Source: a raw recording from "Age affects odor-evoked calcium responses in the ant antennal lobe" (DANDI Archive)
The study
The authors image odour responses in the antennal lobe of living clonal raider ants (Ooceraea biroi), about two weeks old (nurse-like) or two months old (forager-like), to test whether odour coding differs with age. Stimuli are five general odorants, two alarm pheromones or paraffin oil solvent.

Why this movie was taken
It is one of many recordings in that comparison, not chosen for what it shows: a 16-day-old worker given 48% ethanol, a general odorant, triggered from 2.4 to 7.4 s. GCaMP6s reports calcium in Orco-positive olfactory sensory axons in the glomeruli. Two-photon, right antennal lobe; up is lateral, right is anterior (the picture may be rotated or mirrored). Top row: mean of 4 planes 25-70 µm deep; bottom: 4 planes 85-130 µm deep. Left: fluorescence; right: dF/F against the first 3 volumes (dark grey none, brighter a rise, black a fall). 40 volumes 1.21 s apart, 0 to 47.18 s; 0.385 µm per pixel. Only 8 of 33 planes are used, so some glomeruli are missed. Planes are aligned in x and y only: depth shifts can cause flicker or lobe-wide mottling, and bleaching slow dimming. Contrast differs between rows.

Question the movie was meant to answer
Does calcium in the glomeruli change around the ethanol stimulus in this young ant, and if so where, when and for how long?

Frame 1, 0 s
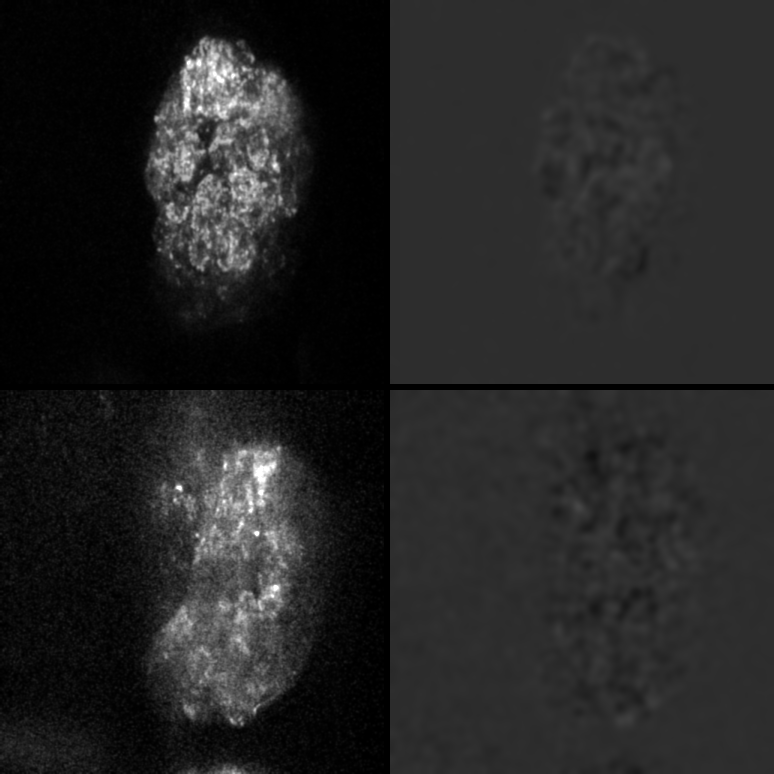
The antennal lobe is at rest, before the odour arrives. It is the first olfactory relay in the ant's brain. In insects generally, sensory neurons expressing the same odorant receptor converge on the same glomerulus, where they synapse onto projection neurons and local interneurons. Clonal raider ants have roughly 500 glomeruli. Orco is the co-receptor that forms the odour-gated channel with each tuned receptor. When odour opens these channels in the antenna, spikes travel to the axon terminals and calcium enters through voltage-gated channels, so GCaMP6s here reports sensory input rather than the lobe's output.

Resting GCaMP6s already outlines the anatomy. In the shallower planes the terminals pack into rounded glomeruli with brighter rims, separated by dark gaps with little labelled axon. In the deeper planes the signal is dimmer, with streaks toward the lateral side that are probably axon bundles entering the lobe. Resting brightness reflects sensor amount and axon density as well as calcium, so bright glomeruli are not necessarily active.

The dF/F shows only faint mottling in both depth ranges and no glomerulus-shaped rise. This volume is part of its own baseline, so near-zero values are expected. The test is whether ethanol recruits a few glomeruli, many or none.

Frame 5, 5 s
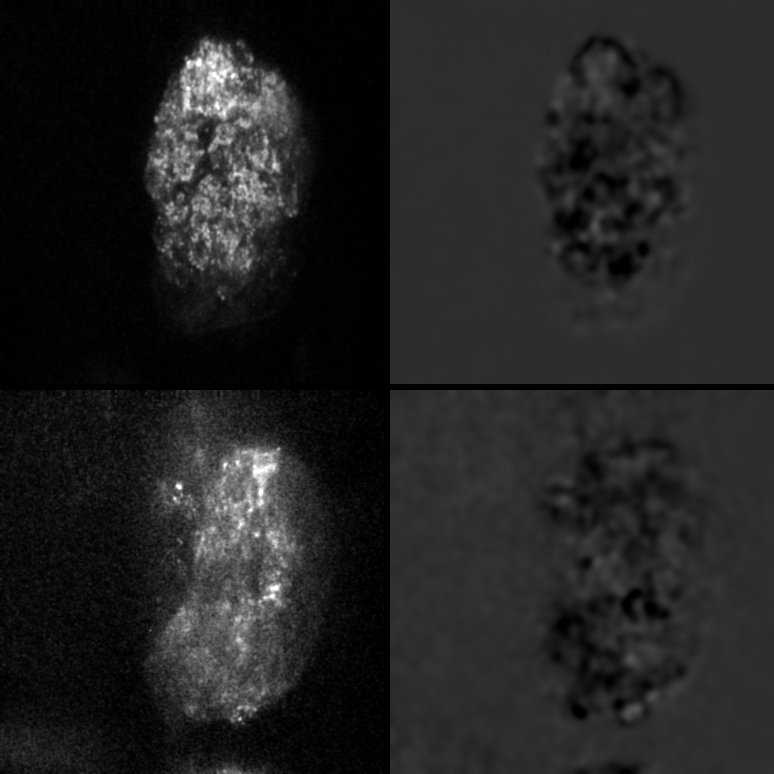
The antennal lobe has probably shifted in depth about 2.4 s after the ethanol trigger, and the shallow lateral pole may show the first trace of calcium entry. The lobe stayed close to baseline through 4 s, then dF/F broke abruptly into dark patches at both depths. The glomeruli themselves look resliced: their rounded outlines blur in the shallow planes, a faint tissue margin appears at the medial pole, and dark bands trace the lateral border. Axon-rich spots in the deep planes show light and dark side by side, as expected when structures move through the imaging planes.

Against these losses, the core of the lateral pole rises by about 12%. A second ethanol trial in this ant shows the same small rise in the same volume, so odour-driven input may be starting there, but it is too small to separate from the shift on its own. Sensory neurons can be inhibited by odour, and in flies GABA receptors on their terminals curb their responses (PMC4994068), so some of the losses could be real calcium drops. Inhibition would not by itself change the anatomy, however. The ant may have moved its antennae or body, perhaps in reaction to the odour, but neither is visible.

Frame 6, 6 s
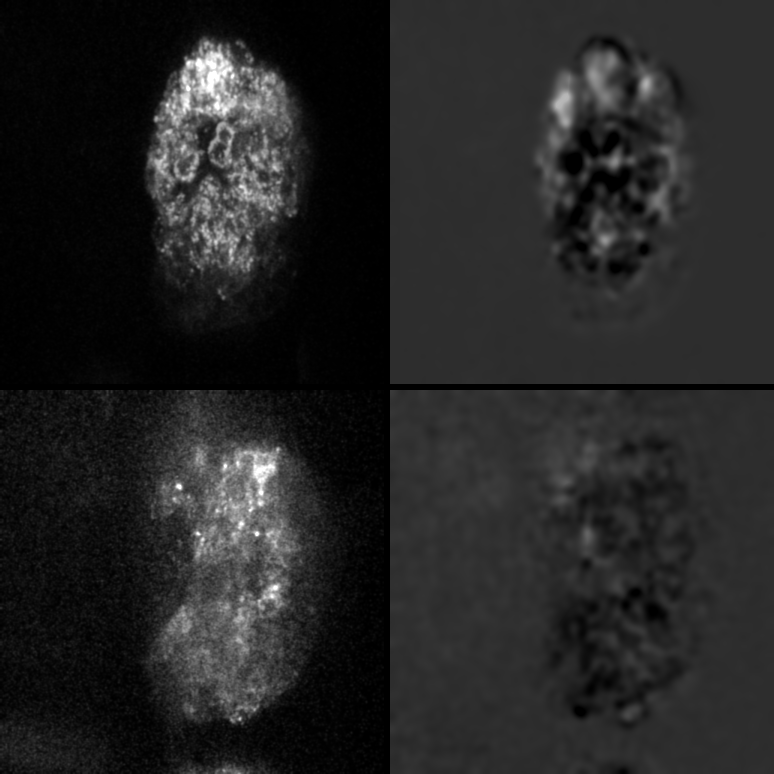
Sensory terminals in the lateral part of the lobe probably begin a calcium response to ethanol, about 3.6 s after the trigger and with the odour still on, while the lobe also moves further in depth. In the shallow planes, a broad patch at the lateral pole and smaller ones on the posterolateral and anterolateral flanks brighten within one volume, to roughly 50-75% dF/F in their cores. The lateral pole also brightens in raw fluorescence while keeping a similar outline, as calcium entering odour-driven terminals would do. A second ethanol trial in this ant raises the lateral pole and posterolateral flank in the same volume, whereas propionic acid raises neither; the anterolateral patch is much weaker in the repeat.

The centre shows that movement contributes too. Two ring-like outlines, one of them pinched, appear beside the central gap where none was clear before. They are probably glomeruli cut through their middle, with sensory terminals concentrated in the rim. Calcium could brighten a rim but would not so easily open dark spaces around it, and deep dF/F losses surround these rings. Similar mottling also accompanies the repeat trial, so the movement may be part of the ant's reaction to the stimulus and could inflate the lateral rises. The deeper planes show only weak posterolateral rises.

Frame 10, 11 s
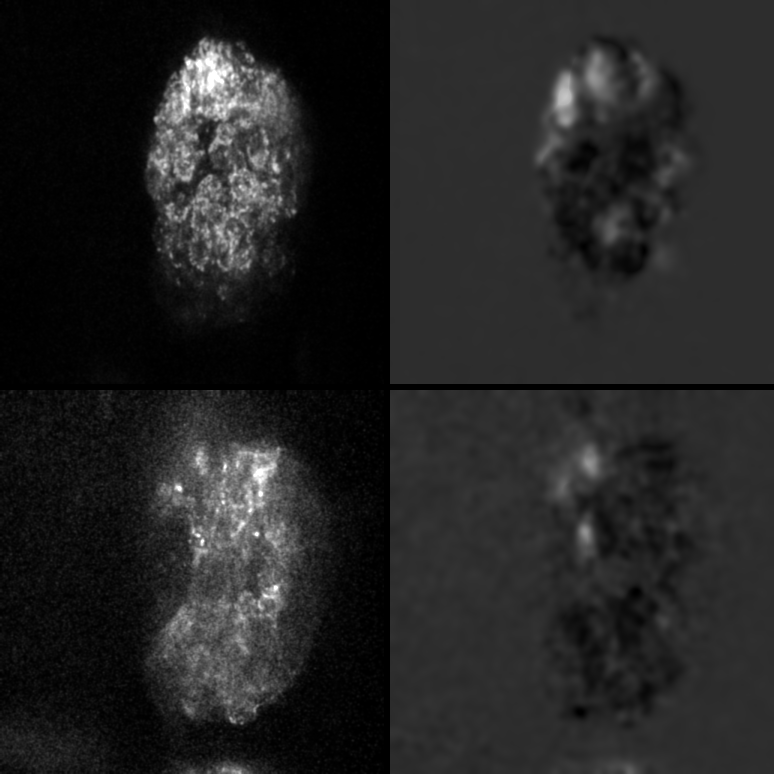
The sensory terminals at the lateral pole and in the posterolateral region now probably hold a real, ethanol-driven calcium rise that has just passed its peak. Most of the central dF/F losses weaken between 6 and 8 s and the ring outlines dissolve, so the lobe is partly settling back in depth. Yet the shallow rises keep growing as it settles: the posterolateral core reaches about 110% and the lateral pole about 60% at 8 s, when the odour has just ended, and both then begin to fall. A signal that grows as the displacement recedes fits odour-driven input to a small set of glomeruli better than movement does, and a second ethanol trial in this ant gives nearly the same map with the same peak time, while propionic acid does not.

Two deep posterolateral spots also strengthen from 7 s. The more lateral one peaks near 10 s and has a counterpart in the repeat trial. The more medial one is still creeping upward with brightening axonal points beneath it and has no counterpart there, so displaced axon-rich tissue may explain it. The anterolateral patch fades from about 55% to below 20%, and reslicing may account for much of it. A smaller medial patch also stays raised.

The shallow rises outlast the end of the trigger by about 3.7 s. Lingering ethanol or prolonged receptor firing could sustain them, with slow GCaMP6s decay adding some tail.

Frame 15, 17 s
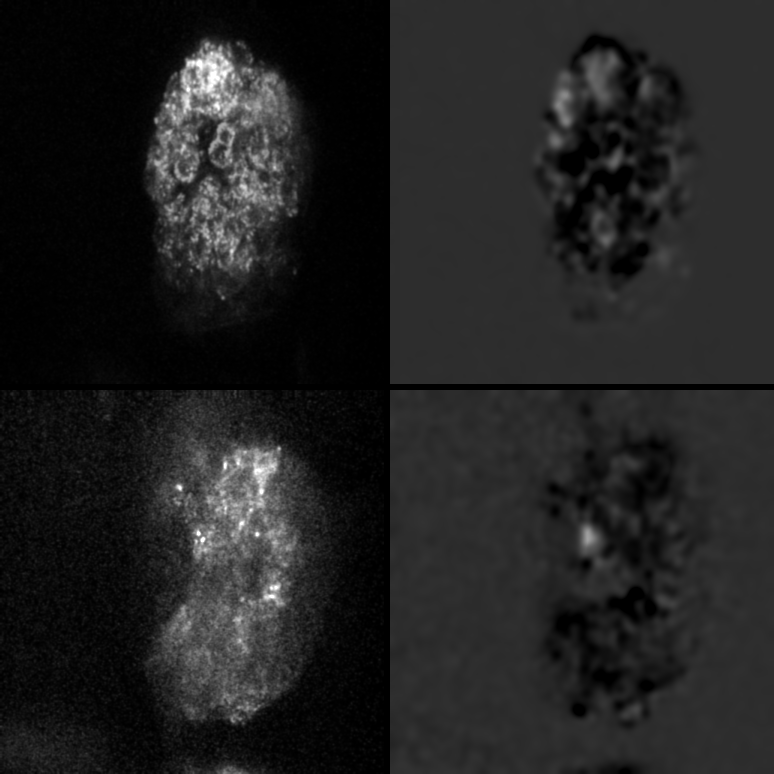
The calcium response in the lateral and posterolateral sensory terminals is declining when the lobe moves abruptly in depth again at 17 s. From 11 to 16 s the anatomy is steady, yet the shallow posterolateral core falls from about 94 to 63% and the lateral pole from 50 to 27%. That decline without reslicing is what falling calcium would produce as ethanol clears. In flies, a 5 s odour can hold calcium in these terminals for tens of seconds, partly through intracellular stores (PMC3226658), so a slow fall is plausible here. The more lateral deep spot also fades after 13 s.

At 17 s dF/F losses spread through both depth ranges, and the pinched ring seen at 6 s reappears beside the central gap. Its return about 10 s after the trigger ended supports reslicing of a glomerulus rather than ethanol-driven calcium. This jump also acts as a control: with the anatomy close to that at 6 s, the lateral pole and posterolateral region are now only about half as bright in dF/F as then, so displacement alone did not make the earlier rise. The lateral pole barely changes across the jump, while the posterolateral core loses a third.

The more lateral deep spot vanishes along with its raw structure, as it did in the 5 s shift, so its strength depends partly on which tissue lies in the planes. The other deep spot survives the jump, but it kept climbing through 16 s instead of falling, which argues against a response.

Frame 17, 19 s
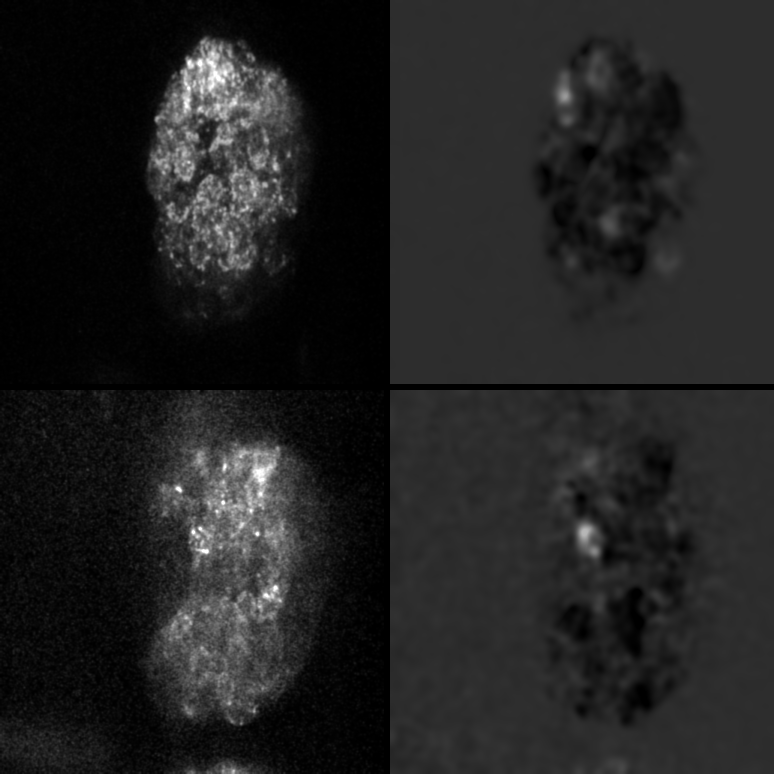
The lobe is settling back in depth, while the ethanol-linked calcium signal in the shallow lateral and posterolateral terminals continues to wane about 12 s after the trigger ended. The pinched ring beside the central gap shrinks at 18 s and is gone by 19 s, and many of the dF/F losses weaken at both depths, as expected if the tissue is returning toward its earlier planes.

The shallow posterolateral spot becomes compact again but stays at about 45% in its core, well below its earlier peak. The lateral pole falls from about 28 to 14% while the planes recover. It had hardly changed when the lobe jumped, so this is more likely the tail of its slow decline than the loss of a displacement artefact. Terminals in both places may still receive some drive from residual ethanol or prolonged receptor firing.

The deep posterolateral spot behaves differently. It strengthens further, to about 65%, with clustered bright points in raw fluorescence. A rise this late, at a place that does not brighten in a second ethanol trial in this ant, fits axon-rich tissue left in the planes by a depth offset better than odour-driven calcium. Farther lateral, the deep spot lost at 17 s returns only faintly.

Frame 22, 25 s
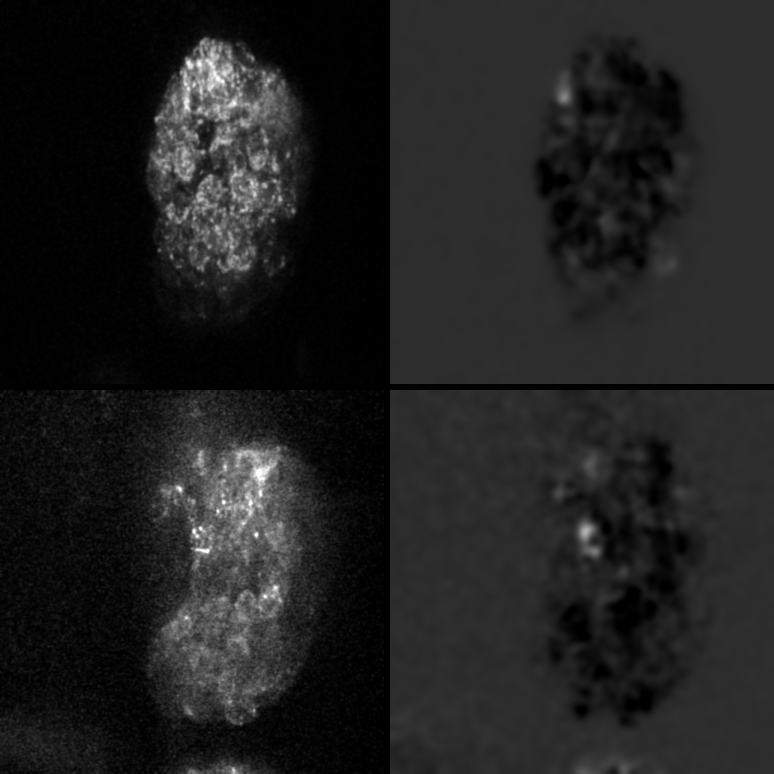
The shallow response and the deep posterolateral spot now clearly separate. In the shallow region, the sensory terminals continue the decline that began after 8 s, and by 25 s only a small posterolateral core remains at about a third of its peak. The lateral pole and the smaller anteromedial patch are back at baseline or close to it. This fits ethanol clearing and calcium being pumped out. The deep spot stays in place and only dims slightly, breaking into separate points, almost 18 s after the trigger ended.

That persistence is unlike the shallow time course. Residual odour could in principle keep some terminals firing, but bright axonal structures left in the planes by a depth offset would also hold steady, and they are the likelier cause.

Meanwhile dF/F losses gradually spread and deepen at both depths. Rounded outlines, probably glomeruli, become clearer in the deep anterior region, so the lobe is probably drifting slowly rather than returning to its starting depth. Bleaching may add to the losses; lobe-wide inhibition is possible, but would not sharpen those outlines. No new glomerulus is clearly recruited.

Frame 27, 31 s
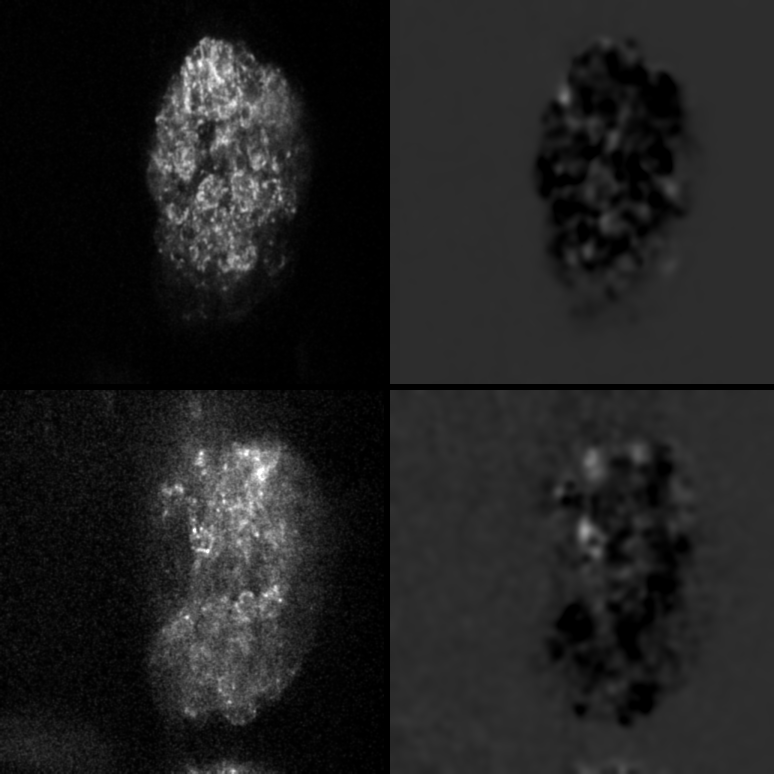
The antennal lobe keeps drifting slowly, and the remaining deep signals look less and less like odour-driven calcium. In the shallow posterolateral region, most of the sensory terminals are back to background by 31 s, with a small core left at about a fifth of its peak. This fits calcium clearing after ethanol is gone, although the loss is now mixed with the spreading dF/F decline.

The deep posterolateral spot dims gradually and becomes patchier, with dark points appearing inside it, while its bright raw structure changes from a short streak with scattered points to a small ring of points. Calcium could be falling there too, but the changing structure suggests axon-rich tissue is passing through the planes.

Two deep spots near the lateral margin strengthen from about 27 s, roughly 20 s after the trigger ended. The more posterior one lies where the more lateral deep spot rose during ethanol and vanished at 17 s, so this site brightens again as the tissue drifts, without odour. A first ethanol response so late is unlikely at the other. Raw axonal points there also rearrange, and the shallow central gap partly fills, so reslicing probably explains both. Bleaching may contribute to the widening losses.

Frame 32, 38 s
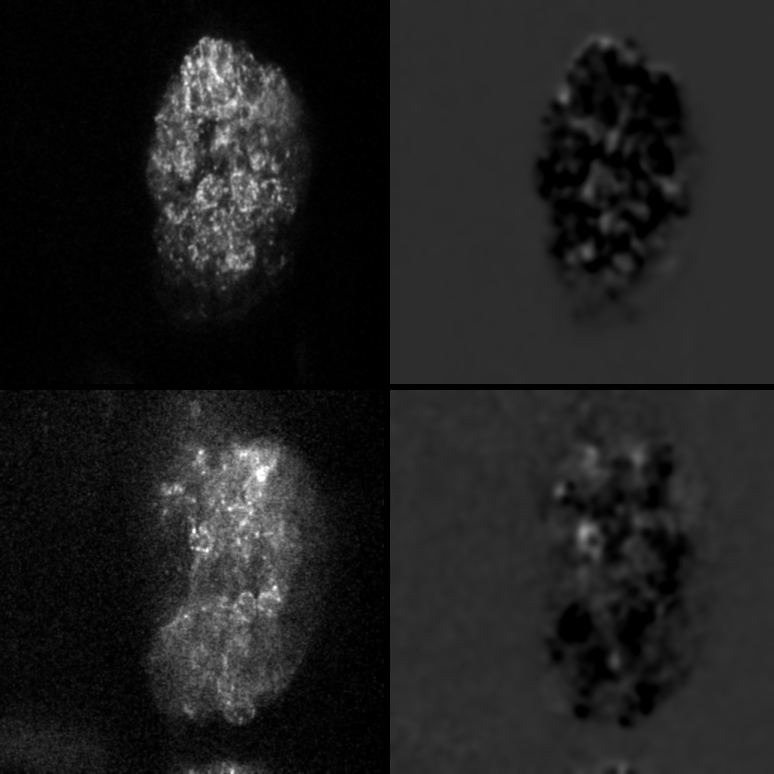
The antennal lobe is now nearly steady apart from a slow drift, and no glomerulus shows a new ethanol response. In the shallow planes the posterolateral terminals stay close to background with only a trace of signal, consistent with their calcium having cleared.

The deep posterolateral spot persists about 30 s after the trigger ended. Its raw points now form a fuller ring, and the dF/F rise likewise surrounds a dark centre. GCaMP6s usually decays within seconds, so its kinetics alone cannot explain this. Axon-rich tissue displaced into the planes is the likelier cause now, although prolonged firing is not excluded.

The more posterior of the two deep lateral-margin spots weakens by 36 s, while a tiny medial point appears from about 35 s and a rounded outline sharpens at the medial pole. Such scattered changes fit continued reslicing. A compact deep posteromedial loss remains; local inhibition could produce it, but so could tissue leaving the planes.

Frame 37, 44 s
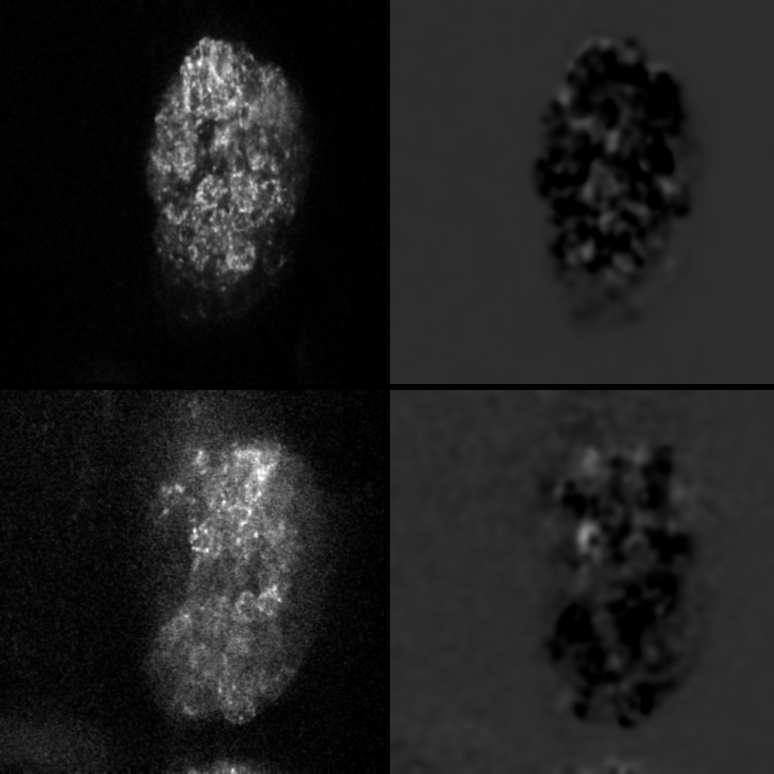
The antennal lobe stays near its drifted state, and no glomerulus gains a new calcium rise by 44 s, about 36 s after the ethanol trigger ended. The deep posterolateral ring keeps its place, its dark centre and most of its brightness, with the same cluster of axonal points beneath it. Ethanol-driven calcium should be falling by now, so this lack of decay further favours displaced axon-rich tissue, although it cannot exclude very prolonged firing.

The small deep spot farther toward the posterior margin is nearly lost by 40 s. From 41 s dF/F losses merge across the deep anteromedial region, while the rounded outline at the medial pole, sharp at 38 s, softens. Anatomy and dF/F changing together point to continued slow reslicing, probably with some bleaching, rather than spreading inhibition.

The shallow posterolateral terminals remain near background. Their earlier rise and fall, shared with the lateral pole and matched in a second ethanol trial in this ant, remains the convincing response, although movement during the odour makes its exact size uncertain.

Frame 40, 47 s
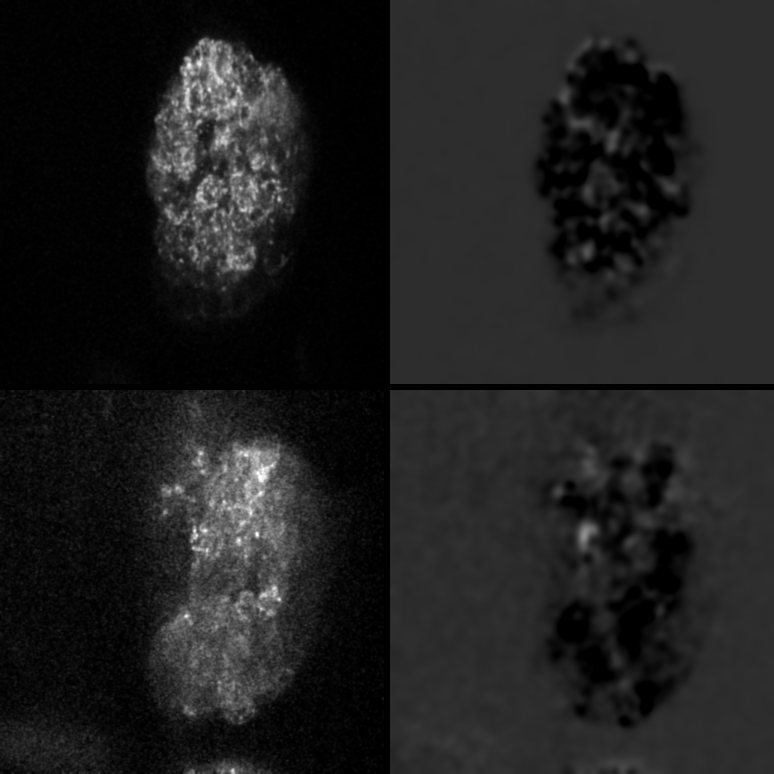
The antennal lobe ends the recording in its drifted state, with no new calcium rise attributable to ethanol almost 40 s after the trigger ended. The deep posterolateral spot stays bright in dF/F, but its ring narrows to a crescent as the axonal points beneath it become less ring-like. A small point at the deep posterior margin brightens from 46 s beside a dark one, and axonal points there sharpen too, so both changes fit slow reslicing better than altered firing. The shallow glomeruli barely change, and the widespread losses persist.

The deep posterolateral signal never returned to baseline and has no counterpart in a second ethanol trial in this ant, so displaced tissue is its likely source. The shallow lateral and posterolateral input behaved differently: it rose at about 6 s, peaked near 8 s, lost about half by 16 s and was almost gone by 31 s, with nearly the same course in the repeat. It is probably a real ethanol response confined to a small part of the lobe. Movement at its onset leaves its size uncertain, and glomeruli in the unsampled planes may also have responded.

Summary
Olfactory sensory axons carry odour signals from the antenna to glomeruli, where spikes admit calcium into their terminals and brighten GCaMP6s. The lobe was at rest at 0 s and stayed near baseline until 4 s. At 5 s, with ethanol on, it probably shifted in depth. From 6 s the lateral pole and posterolateral terminals brightened, peaking near 8 s at about 60 and 110% in their cores, with a deep posterolateral spot alongside. These rises fell steadily while the anatomy was stable, losing about half by 16 s. A second shift at 17 s briefly brought back a ring-like outline seen at 6 s, but not the size of the lateral rises. The lateral pole was at baseline by about 24 s and the posterolateral region almost so by 31 s, as expected when odour clears and calcium is removed. A more medial deep spot never recovered: it climbed until 19 s, became a ring by 38 s and a crescent at 47 s as the axonal points beneath it rearranged, so displaced tissue is likelier than continued firing. Widespread losses grew late, probably from slow drift and bleaching.

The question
Yes, probably. Ethanol raises calcium in sensory terminals at the shallow lateral pole and posterolateral flank, covering roughly a tenth of the shallow lobe. The rise is clear at 6 s (perhaps starting at 5 s), peaks at 8 s, just after the trigger ends, and takes about 7 s to halve. A deep spot beside it, peaking near 10 s, probably belongs to the same response, though it is sensitive to depth. The same regions rise and fall at the same times in a second ethanol trial in this ant, and not when it receives propionic acid. Movement began at nearly the same time in both ethanol trials and could inflate the rise, but it recurs at 17 s without recreating it. The medial deep spot (11 to 47 s) is absent from the repeat and is probably displaced tissue. In two other young ants given ethanol, one shows a weaker lateral rise and the other no clear one, so strength may vary between animals or with the planes sampled. No solvent trial was compared, and unsampled glomeruli may also respond.

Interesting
1. The lobe moved during ethanol and again at 17 s. A similar mottling appears at 5 to 6 s in the repeat ethanol trial but not with propionic acid, so the first movement may be part of a reaction to ethanol. The second is absent from the repeat and was probably spontaneous. Confidence is moderate for movement and low for its cause. Filming the antennae and body during ethanol and solvent trials would test this.

2. The response outlasts the odour by more than 10 s, longer than GCaMP6s alone should allow. In flies, a 5 s odour can evoke terminal calcium lasting tens of seconds, partly from intracellular stores (PMC3226658); lingering ethanol is a simpler alternative. Confidence in internal stores is low. Measuring ethanol at the antenna and firing in the sensory neurons, then blocking store release, would separate them.

3. A deep posteromedial loss begins with the 5 s shift and deepens to the end. Presynaptic inhibition by local interneurons could lower calcium there, but the same place also darkens with propionic acid and in the repeat, so reslicing and bleaching are likelier. Confidence in inhibition is low. Full-depth registration with a calcium-insensitive marker, then blocking GABA receptors, would test it.

